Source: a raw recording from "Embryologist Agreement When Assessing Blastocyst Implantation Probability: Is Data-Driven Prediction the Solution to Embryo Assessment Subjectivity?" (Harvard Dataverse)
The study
The deposit holds 143 time-lapse recordings, each of one human IVF embryo. Its spreadsheets show that embryologists and a model graded the videos for implantation probability, and that three embryologists gave Gardner scores. There are no treatment or control groups.

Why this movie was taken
It is one of the embryos collected for grading, not chosen for any particular event. One living embryo lies in a round microwell of a time-lapse incubator (EmbryoScope-type, inferred). Grey is label-free transmitted light at one focal plane; the large ring is the well wall. 477 frames, about 15 min apart, run from 0.6 h to 119.5 h on the instrument's clock (zero inferred: insemination); frame 100 = 25.2 h, 200 = 50.4 h, 300 = 75.3 h, 400 = 100.2 h. No stimulus or treatment is recorded; insemination method, culture conditions and pixel size are unknown. Frames were resampled to even steps, so a few repeat; a later part with no embryo in view was cut. Corner labels are blanked and there is no registration; abrupt whole-field shifts in position, focus or brightness are probably from the instrument or dish handling. This embryo's grades and outcome are not given.

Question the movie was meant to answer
How does this embryo change over its time in culture, when do any changes occur, and what is visible on which its implantation probability could be graded?

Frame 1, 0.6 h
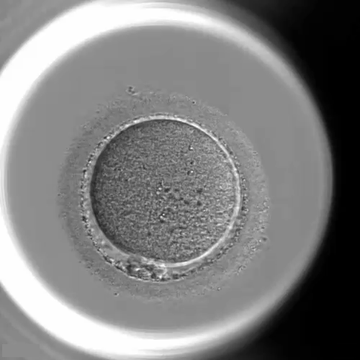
The subject is a human egg at the very start of development, a single large cell inside its glycoprotein coat, the zona pellucida. The zona forms the broad pale layer with a rough outer edge, and the narrow perivitelline space between it and the cell is lined with granular material. In human eggs generally, sperm entry triggers calcium oscillations that release cortical granules, complete meiosis II and extrude a second polar body. Two pronuclei then form, meet and break down before the first cleavage. Early divisions run on maternal stores until the embryonic genome takes over around the 4- to 8-cell stage, after which cells compact and build a blastocyst. The recording follows how far and how regularly this embryo travels that path, the evidence on which graders judge implantation potential.

At 0.6 h the cell is undivided, with evenly granular cytoplasm, a few refractile inclusions and no visible pronuclei, as expected so soon after insemination. A clump of fragments in the widened perivitelline space is probably a broken-up first polar body, implying a mature metaphase II egg. The cumulus cells are gone, which at this hour suggests stripping for sperm injection (ICSI), though the method is unrecorded. Fertilization itself cannot yet be confirmed.

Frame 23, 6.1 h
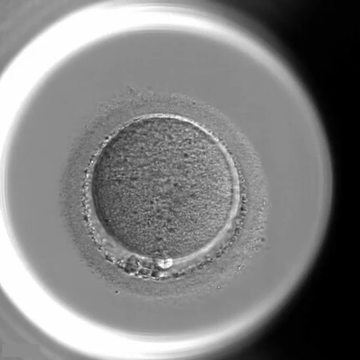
The egg has probably resumed meiosis II and extruded its second polar body, the first sign that it was activated. Between about 2.3 and 3.3 h a protrusion rises between the cell surface and the old fragments. It then recedes or is reshaped, and by 6.1 h a distinct round, refractile body sits against the cell beside the clump. Human eggs generally extrude this body a few hours after sperm entry. The meiotic spindle, anchored at the cortex, sends one chromatid set into a tiny cell, so nearly all the cytoplasm stays with the zygote. The location fits, since the spindle usually lies near the first polar body.

The fragments keep this identification uncertain, because one of them could simply have shifted or come into focus. The inclusions change position and the cytoplasm stays evenly granular, but no pronucleus is visible in this plane, so normal two-pronuclear fertilization remains unproven.

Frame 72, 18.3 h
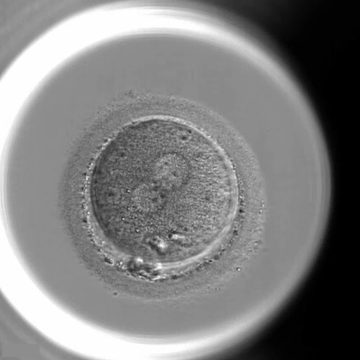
Fertilization is now confirmed as two-pronuclear: the egg and sperm genomes have each been packaged into a nucleus, and the two have met. Two faint clearings emerge near the cell centre by about 6.6 to 6.8 h, within the usual range for human zygotes (PMC11540439). By 7.3 h they already lie side by side with nucleolar precursor bodies inside, and by 12.1 h they are clearly abutting. In human zygotes generally, the sperm centrosome organizes microtubules along which dynein draws the pronuclei together; here they assemble so close that little of that journey is seen.

From 12.1 to 18.3 h the pronuclei stay together and enlarge modestly, probably through nuclear import and chromatin decondensation while DNA replicates. The smaller one keeps its nucleolar bodies mostly facing its partner, consistent with the chromatin polarization that brings the two genomes close before mitosis. Both envelopes look blurrier at 18.3 h, but the pronuclei persist, so this may be focus.

The refractile body separates from the fragment clump by 11.3 h and overlies the cell from 12.1 h, appearing as two pieces by 18.3 h. This is probably the second polar body sliding over the surface and deforming or fragmenting, although cytoplasmic inclusions are possible.

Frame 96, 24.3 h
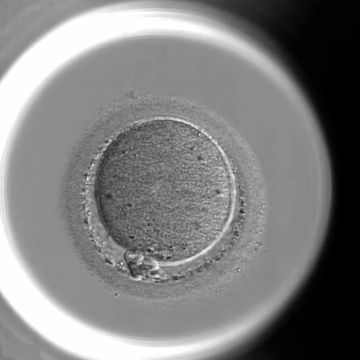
The zygote has left interphase and entered its first mitosis. Both pronuclei are still visible at 21.8 h and neither is clear at 22.1 h, so their envelopes broke down within about 15 min. In zygotes generally, rising CDK1-cyclin B activity disassembles the lamina and nuclear pores, releasing condensed chromosomes. At 19.3 h the envelopes are sharp, so the earlier blur was focus. Nucleolar bodies then crowd the interface by 20.3 h, clearest in the larger pronucleus, consistent with chromatin clustering there before breakdown.

The cell remains single from 22.1 to 24.3 h, with a faint smoother patch near its centre that may mark the forming spindle. In other human zygotes the two parental chromosome sets gather on a first spindle that varies in shape and can look dual (PMC11199590), and furrowing follows breakdown by a median of 165 min (PMC9643329).

The refractile body returns to the fragment clump by 20.3 h, outside the cell, which favours a mobile second polar body over a cytoplasmic inclusion. The perivitelline space beside it widens as the cell pulls back slightly, probably through cortical contraction or repositioning.

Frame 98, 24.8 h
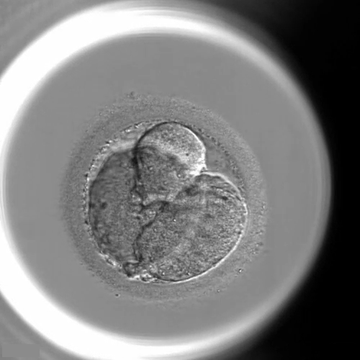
The zygote has begun cytokinesis, and it appears to be splitting into three rather than two. It is round at 24.3 h; by 24.6 h deep furrows fold its surface, and by 24.8 h three large, unequal lobes meet near the centre, with small blebs along the junctions. Furrowing starts about 2 to 3 h after pronuclear breakdown, so the timing is ordinary but the geometry is not.

In dividing cells, spindle midzones and astral microtubules activate RhoA at the cortex, and actomyosin contracts there. Three furrows suggest a tripolar spindle, perhaps from extra or split centrosomes, which in other human zygotes often missegregates chromosomes and lowers implantation potential. The spindle is not visible here, however. One focal plane cannot show that all the furrows are complete, so a lobe could still be reabsorbed, leaving two cells. One furrow ends at the polar body clump, as first cleavage planes often do.

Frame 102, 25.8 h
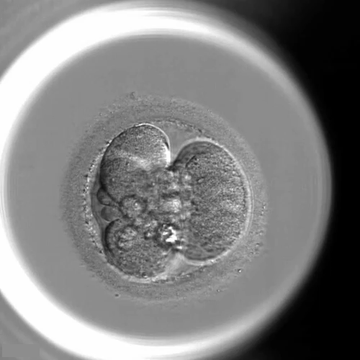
Cytokinesis continues as a disorderly remodelling of the whole surface, with furrows opening and some closing again. By 25.3 h extra furrows cut the embryo into about five lobes. The one splitting the right-hand mass then shortens, leaving a curved trace at 25.6 h, and by 25.8 h that mass is one large, smooth cell. The small lobe on the opposite side also disappears between these last two frames, leaving small blebs at the margin; it may have been reabsorbed, fragmented or rotated out of the plane.

Furrows that regress probably lacked a stable midzone, so scattered RhoA-actomyosin activity pinched the cortex without completing abscission. By 25.8 h three unequal major cells remain, with fragments between them. This still fits a tripolar division, but the regression shows that lobe number is a poor guide to spindle poles, and hidden cytoplasmic bridges could remain. Round bodies near the centre could be fragments or re-forming nuclei. The polar body clump moves into the cleft. Direct uneven cleavage with fragmentation would lower a grader's estimate.

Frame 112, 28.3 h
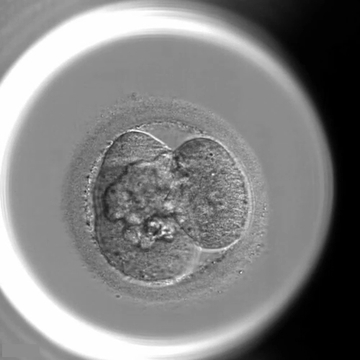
The embryo is leaving cytokinesis: its outer surfaces calm and the large cells spread against one another, but the partition between the two left-hand cells becomes harder to follow. The marginal blebs are gone by 26.3 h, and the lower cell's cytoplasm extends up the flank beside its upper neighbour. At 27.1 h the upper cell is still distinctly rounded; by 28.3 h the left side has one nearly smooth outline, enclosing or overlapped by a lobulated central mass.

Falling cortical actomyosin tension after mitosis, with cadherin adhesion, probably lets the cells flatten together. Partial furrow regression and re-fusion is also possible, as is simple overlap in depth, so three cells can no longer be counted securely. The central mass is probably clustered fragments or a blebbing, partly fragmented cell. One round body stands out sharply between the cells at 27.1 h, favouring a fragment over a nucleus, then joins this mass. No definite nuclei are visible. Obscured cell number and heavy fragmentation would still weigh against implantation.

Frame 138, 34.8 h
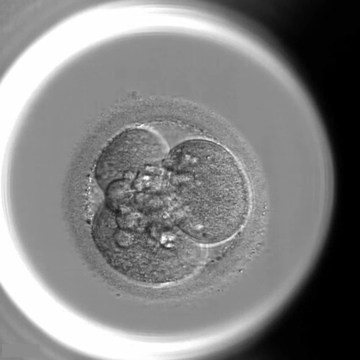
The embryo settles into what is probably a prolonged interphase with three large, unequal cells and a core of fragments. By 29.3 h the upper-left cell has rounded away from its lower neighbour, opening a cleft. The boundary persists through 34.8 h, so the lost partition at 28.3 h was probably overlap or close flattening rather than lasting fusion. A late furrow finishing an incomplete division, or a rapid second cleavage of one left-hand cell, remains possible; either would be abnormal so soon after first cleavage.

The upper cell looks larger by 31.6 h, probably because it shifts into the focal plane, since blastomeres do not normally grow between cleavages. It then settles back against its neighbours. The central mass resolves into separate bodies, including a persistent smooth sphere between the left-hand cells that could be a large fragment or small blastomere. No clear nuclei are visible, so chromosome distribution remains unknown. Three cells and persistent fragmentation support a poor early grade.

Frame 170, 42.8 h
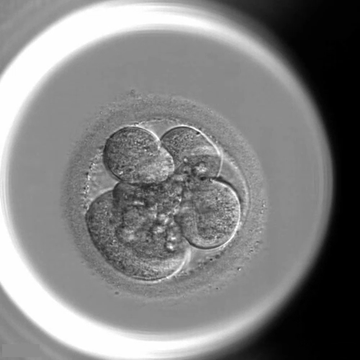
The embryo enters its second round of cleavage, with its blastomeres out of step. The largest cell furrows at 36.0 h and is two separate, somewhat unequal daughters from 36.3 h, about 11.5 h after first cleavage. That is an ordinary cycle length for human embryos, so this cell had probably completed S phase and built a working spindle despite the disorderly first division.

The lower cell probably follows about 3 h later, dividing in depth. It is one broad cell at 39.0 h; by 39.3 h it has narrowed and a curved contour crosses it, and from 39.5 h a pale, smooth crescent lies beyond the right-hand cells where there was none before. So fast a change fits cytokinesis that leaves one daughter below the focal plane, although a rolling cell or shifted neighbour could look similar. At 42.8 h the upper-left cell is notched into two unequal lobes, perhaps an early furrow, but overlap remains possible.

At least four large cells are now present, probably five. Central fragments persist, repacking as the cells move, and no nuclei are clear enough to exclude missegregation or multinucleation. Continued cleavage shows viability, but asynchrony, unequal cells and fragmentation would still lower the grade.

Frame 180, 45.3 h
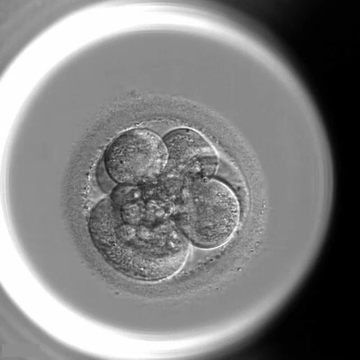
The upper-left cell probably completes its delayed second-round division, making at least five large cells and probably six. The notch at 42.8 h deepens by 43.0 to 43.3 h into a cleft between two lobes, so it was probably a true furrow rather than overlap. By 43.6 h one lobe lies over the other, and from 44.1 h a rounded cell sits in front of a smooth crescent occupying formerly empty perivitelline space. The daughters have probably slid into different depths as mitotic rounding relaxed and they repacked inside the zona. Furrow regression with an unrelated cell drifting behind is less likely, and abscission cannot be seen.

This cell divides about 7 h after the largest cell furrowed and about 4 h after the lower cell's probable division. Such a lag could reflect checkpoint delay, unequal cytoplasm or chromosome imbalance from the disorderly first cleavage, but none is demonstrated. The other large cells stay quiet, the pale crescent beyond the right-hand cells persists, and the fragments only repack. Continued viability is clear, but the asynchrony and fragmentation still count against the embryo.

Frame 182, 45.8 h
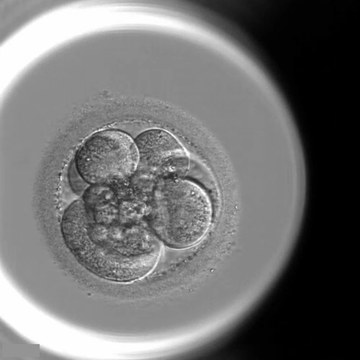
The embryo has paused between cleavages: no blastomere gains a furrow, rounds up or divides in this half hour. The cells keep the same contacts and outlines as the well and embryo shift together, so that displacement is instrumental rather than cell movement.

The upper-left cell still lies over its smooth crescent, and no regression is seen. This modestly supports two daughters settled at different depths, though abscission remains unproven. The similar crescent beyond the right-hand cells is present in both frames. It is probably the lower cell's out-of-focus daughter, since it appeared at the moment that cell changed shape, although the inner boundary of the zona is not wholly excluded. Five large cells are therefore a cautious count and six a likely one.

The central fragments change slightly in relief, and a small refractile body between the right-hand cells is no longer distinct, probably through minor repacking or focus. Fragments are not visibly being reabsorbed, and no clear nuclei appear. The interval therefore adds little to the grade: fragmentation and uneven cells persist.

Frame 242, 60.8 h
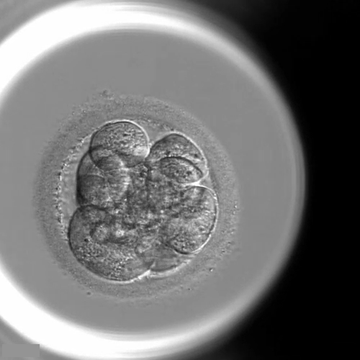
The embryo enters a third round of cleavage, led by the right-hand lineages. It stays quiet through 51.0 h. At 51.5 h the large right-hand cell is notched, and by 51.8 h it is two: one daughter drawn inward among the fragments, the other settling at the lower margin, about 15 h after that lineage last divided. The pale crescent beyond it then spreads into the vacated space and by 53.3 h is a large cell in focus, so it was a hidden blastomere rather than zona. Between 54.5 and 54.8 h this cell abruptly becomes smaller, a granular cell bulges beside it and a new pale crescent appears outside. That is consistent with its own division, again after about 15 h, though repacking could look similar.

In the upper-left group the partner that lay behind rises to the top by 52.8 h, while the front cell slides below it, elongated. It is bent at 55.8 h and rounder by 57.3 h, so it was probably squeezed by repacking; no division is clear.

By 60.8 h at least seven sizeable cells are visible, including two overlapping at the upper right. The lower-left cell keeps its size and outline throughout, suggesting delay. Cells now cover much of the fragment core, so its reduced prominence need not mean reabsorption. Outlines remain separate and notched, without compaction. In human embryos generally, genome activation falls around this stage. Near-eight-cell progress helps the grade, but unevenness still counts against it.

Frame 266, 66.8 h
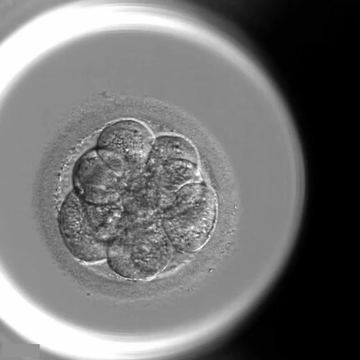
The slow lower-left cell finally divides, so the delay I noted at 60.8 h was not permanent arrest. It is one broad cell at 63.0 h, but by 63.3 h a wide cleft separates a smooth left daughter from a lower one, which becomes irregular and ruffled from 63.8 to 64.5 h. The lower daughter rounds out by 65.3 h, probably as cortical actomyosin relaxes after cytokinesis and the cells spread again. About 24 h separate this division from the lineage's probable earlier one near 39 h, a long cycle beside the 15 h or so of the right-hand cells.

The upper-left cell also becomes rounder by 61.8 h and stays so. This could be mitotic rounding or repacking; its internal curves may be overlapping neighbours, and no furrow is clear.

About eight sizeable cells are now likely, with the pale cell partly hidden behind the lower daughter. Contacts tighten slightly between the two top cells, but the scalloped outline shows no compaction. Resumed division helps the grade; asynchrony and the persistent fragmented core still lower it.

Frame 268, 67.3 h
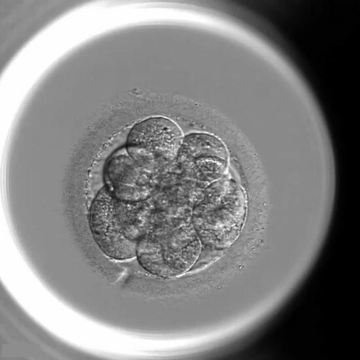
The embryo's cells pause, but the zona pellucida acquires a narrow gap across much or all of its thickness, beside the cleft between the lower-left daughters. The coat was continuous there at 66.8 h. A straight, localized channel appearing within half an hour, as the well shifts, is most simply an operator's opening, probably laser-assisted hatching on day 3. No such procedure is recorded, and a crease or adherent debris remains possible. The embryo itself is an unlikely cause, since no cell presses into the channel and no blastocoel exists to stretch the coat.

About eight sizeable cells remain, with no obvious loss or lysis, so this frame gives no evidence of blastomere removal. The upper-left cell stays round without a furrow, and the fragmented core persists. In other embryos, such an opening lets a blastocyst herniate early, before the zona thins. Later zona thickness and hatching would therefore be less reliable signs of expansion, and the gap itself says nothing about this embryo's competence.

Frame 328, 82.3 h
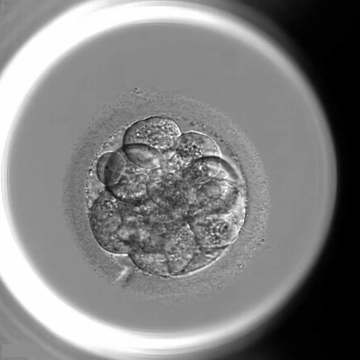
The embryo completes at least one more cleavage and then begins, patchily, to draw its cells together. The large right-hand cell, single at 69.8 h, is crossed by new boundaries at 72.3 h and replaced by at least two smaller cells by 74.8 h. At the upper left, a small rounded lobe emerges beside the large round cell from 77.3 h and stands out by 82.3 h. It could be a small daughter, a large fragment or a hidden cell being displaced; no furrow settles which. About ten or more cells are likely.

From about 79.8 h the cleft between the lower cells becomes shallower and inner borders blur, consistent with early compaction, in which E-cadherin adhesion and cortical actomyosin flatten contacts. Overlap in depth could also hide borders. The upper cells remain distinctly rounded, so compaction is incomplete and some cells may be excluded. Clear spots near the lower-left cells, possibly vacuoles or intercellular spaces, appear by 72.3 h and fade. The zona gap persists with no cell entering it. Progress helps the grade; uneven cells still lower it.

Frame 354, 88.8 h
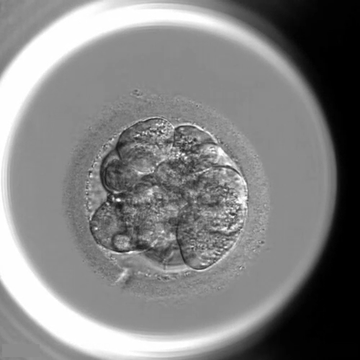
The embryo's compaction stays partial and unstable, and its cells then rearrange abruptly. Between about 84.3 and 85.3 h the lower cells lose their visible borders and share one smooth outline, but borders are back by 86.0 h. Stronger E-cadherin contacts and a contractile free cortex probably flattened them together briefly; overlap or focus could contribute. On the right, the two upper cells' shared border blurs from about 87.5 h, giving a broad outline at 88.8 h, but their boundary with the lower-right cell remains traceable throughout. The smooth contour is therefore not proof that these cells have compacted.

A large lower cell looks rounded at 87.0 to 87.3 h. By 87.8 h the lower group has pulled back from the zona, opening perivitelline space and exposing a faint crescent, perhaps an out-of-focus cell. Division or contraction could have triggered this. Tissue withdraws from the zona gap rather than entering it.

The large upper-left cell covers its small neighbour by 87.8 h, and two overlapping contours are visible there by 88.3 h; a division and a sliding neighbour are both possible. Coarse granules gather in the right-hand cell and lie near its outer side by 87.5 h, perhaps organelle clustering. A clear sphere in the lower-left cell, visible from about 85.3 h, sharpens, probably a vacuole or fragment. Unstable, patchy compaction near 88 h limits the grade.

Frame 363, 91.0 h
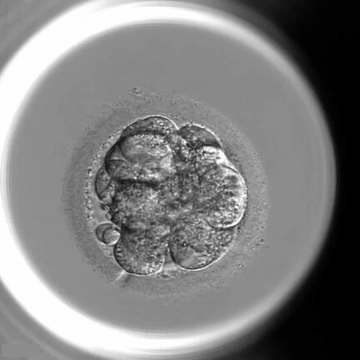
The embryo repacks abruptly, and its partial compaction gains no ground. Between 89.0 and 89.5 h the lower-left lobe disappears from its old position and a broad cell comes to fill the open perivitelline space below, probably as contractile cortex and shifting adhesions reposition the cells, though rolling of the whole group could contribute. That cell now abuts the inner end of the zona gap without entering it.

The clear sphere is left at the margin, paired with a small rounded body outside the main mass. This favours a fragment or a vacuolated small cell excluded from compaction over a vacuole inside the large cell.

On the right, the boundary between the upper pair and the lower-right cell, visible all along, opens into a notch by 90.0 to 90.3 h that sets two lobes apart by 91.0 h. The cells are probably rounding and loosening an existing contact rather than making a new furrow, as cells often do around division; focus or a slight roll could exaggerate it. Where their outline had looked shared, adhesion was evidently weak. The upper-left group resolves into two oval cells with a pale crescent outside them, so it too remains lobed. Incomplete compaction and cell exclusion lower the grade.

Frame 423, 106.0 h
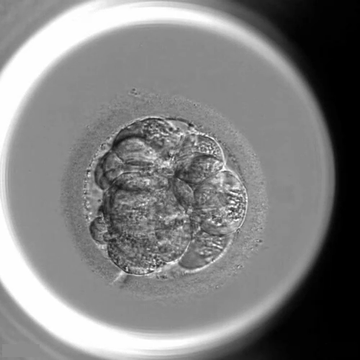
The embryo separates into a compacting lower-left mass and a set of cells left outside it. The cleft beneath the lower-left lobe is still open at 96 to 99 h and becomes shallow by about 101 h. By then a broad, granular mass partly overlaps the lower-right cell, and its outline becomes nearly continuous by 105 h. Cadherin adhesion and cortical tension are probably drawing these cells together, although overlap in depth may hide borders.

The upper and right-hand cells stay sharply bounded through 106.0 h. The right-hand lobe again shows a border between two cells from about 93.5 h, and it never rejoins the lower-right cell, so the outline these cells seemed to share at 88.8 h was not lasting compaction. Mitotic rounding alone cannot explain so long a separation. Their cytoplasm segregates clearly by 95 h into smooth areas and coarse refractile granules, which may mean arrest or early degeneration, but no lysis is seen.

No definite blastocoel is present. Euploid embryos that reached blastocyst began cavitating at a median of 99 h (PMC11540439), so this one is probably late. Partial compaction leaves fewer cells to build a blastocyst and lowers the grade; nothing enters the zona gap.

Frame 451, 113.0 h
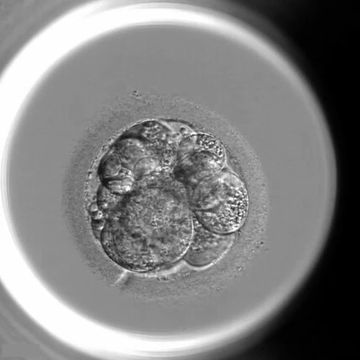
The lower-left mass takes on a rounder, tauter outline, possibly by further compaction, by rounding of a large cell within it, or by starting to cavitate. It is irregular and continuous with a transverse lobe above it at 106.0 h. By 110.8 to 111.8 h a deepening cleft sets that lobe apart. From 112.0 h the mass is nearly circular, about 0.6 of the zygote's original diameter, and by 112.5 h a smaller, finely granular round contour stands out on its face. The transverse lobe is replaced between 112.0 and 112.8 h by smaller bodies pressed against the upper-left group, so it more probably divided or rolled upward than was drawn into the mass.

Cortical tension alone could round the mass, and a cell rounding for mitosis could give the inner contour. Early fluid accumulation, driven in blastocysts generally by trophectoderm Na+/K+-ATPase and sealed by tight junctions, could also do so, but no clear cavity, inner cell mass or zona thinning confirms it.

The upper and right-hand cells stay excluded, their coarse granules still clustered toward the outside, and the marginal body beside the mass now appears as several small pieces, suggesting fragmentation. Without a definite blastocoel at 113 h, the embryo is delayed, which lowers the grade.

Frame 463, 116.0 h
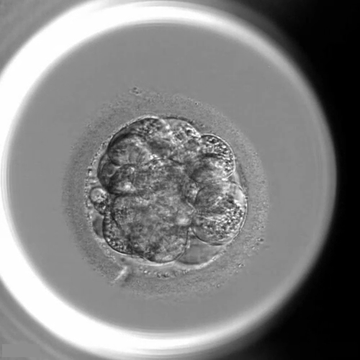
The lower-left mass loses the taut, round form it had at 113.0 h, so that rounding was transient rather than steady progress toward a blastocyst. Its edge is still smooth at 113.5 h and broadens by 114.0 to 114.5 h, when a bent transverse lobe again lies above it. Then it draws in and breaks into lobes: a cleft opens at its lower margin by 115.0 h, and by 115.2 h two or three rounded cells stand out there. Division of cells within the mass fits so quick a change after rounding, although no furrow can be followed to completion. Alternatively, cortical actomyosin tension rose and relaxed while adhesion failed to hold the cells together. Collapse of a small fluid space is possible, but no cavity was seen, so the early cavitation I considered is now less likely.

The upper-left cells also reshape and repack, showing that the tissue remains active. The right-hand cells stay excluded, with their coarse granules still clustered outward. The marginal fragments change form, and nothing enters the zona gap. Unstable compaction and no blastocoel at 116 h point to a low grade.

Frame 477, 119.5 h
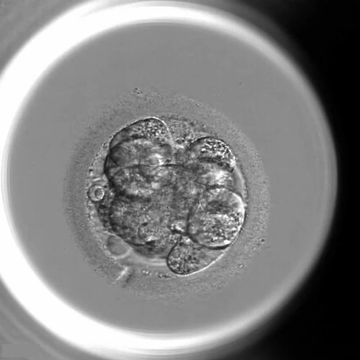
The embryo ends the recording without visibly forming a blastocyst: its lower-left mass draws inward again, but its cells do not seal into one epithelium. Between 116.5 and 117.8 h the granular lobe at its outer edge is drawn in or passes out of view, and the lower margin then pulls away from the zona. Cortical actomyosin contraction probably drives this, though rolling of the mass could contribute.

As it retreats, the pale crescent beneath the right-hand cells becomes a sharply bounded cell by 117.8 h, its granules gathered at one end. It is probably another excluded cell that rolled or came into focus, rather than a new daughter. A cleft also opens between the upper groups, and a smooth pale sphere, probably a fragment, shifts along the margin toward the zona gap without entering it.

At 119.5 h there is no clear blastocoel, inner cell mass, trophectoderm or zona thinning. Continued movement shows living tissue, but delay, exclusion and fragmentation support a low implantation grade; later recovery or arrest remains unseen.

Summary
A fertilized egg must combine two genomes, divide evenly on maternal stores, switch on its own genes, then seal its cells into an epithelium that pumps fluid. This embryo managed the early steps and faltered later. Two pronuclei were visible by about 7 h and gone by 22.1 h. At 24.6 to 24.8 h the zygote furrowed into three lobes; some later furrows regressed, leaving three unequal cells and a core of fragments. Further cleavages came out of step: one cell divided at 36.0 h, a second probably in depth at 39.3 h, the third at 43 h, others from 51.5 h, and the slowest at 63.3 h, giving about eight cells. A narrow zona gap, probably made by an operator, appeared by 67.3 h. Patchy compaction began near 80 h; lower cells briefly shared an outline at 84 to 85 h, then the embryo rearranged abruptly at 87.8 and 89.5 h. A lower-left mass rounded at 112 to 113 h and broke into lobes by 115 to 116 h, through division, fluctuating cortical tension or weak adhesion. At 119.5 h cells remained excluded and no definite blastocoel was visible.

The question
The movie answers partly. It shows clearly what changed and when: two-pronuclear fertilization (about 7 to 21.8 h), abnormal first cleavage (24.6 to 25.8 h), asynchronous divisions (36.0 to 72.5 h) and unstable compaction (about 80 to 119.5 h). Gradable evidence includes normal pronuclear number and continued division in its favour. Against it stand probable direct cleavage to three, unequal cells, persistent fragments (25.8 and 45.8 h), excluded cells (from about 90 h) and no recognizable blastocyst at 119.5 h, so inner cell mass and trophectoderm cannot be scored. In one clinic only four of 922 zygotes cleaving directly into three reached blastocyst (PMC11180787). I would expect a low grade. Implantation itself, chromosome content and later recovery are not shown, and one focal plane leaves cell counts approximate.

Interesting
1. The first division made three major lobes although only two pronuclei were seen. A tripolar spindle, perhaps from extra or split centrosomes, could have scattered chromosomes. In other embryos, tripolar divisions gave cells with partial genomes that arrested or were excluded at compaction (PMC5575028). Three-way furrowing is fairly certain, its cause uncertain. Imaging spindle poles and chromosomes live in donated zygotes, then sequencing single blastomeres, would test this.

2. Cells later left out of the mass separated coarse granules from smooth cytoplasm, first evident in a right-hand cell by about 87 h and in several by 95 to 106 h, with granules mostly clustered outward or at one end at 119.5 h. This could be polarization without adhesion, or organelle clustering in arrested cells. The segregation is clear, the meaning a guess. Staining for apical PARD6B, mitochondria, lipid and death markers would separate these.

3. Cells shared a smooth outline and then parted twice, at 84 to 86 h and 113 to 116 h, while one right-hand boundary never disappeared. Aneuploid cells may fail to hold contacts, or division may loosen them. Loss of the smooth outlines is clear; rolling or overlap could contribute. Volumetric imaging of E-cadherin and myosin, with sequencing of excluded and compacted cells, would help.

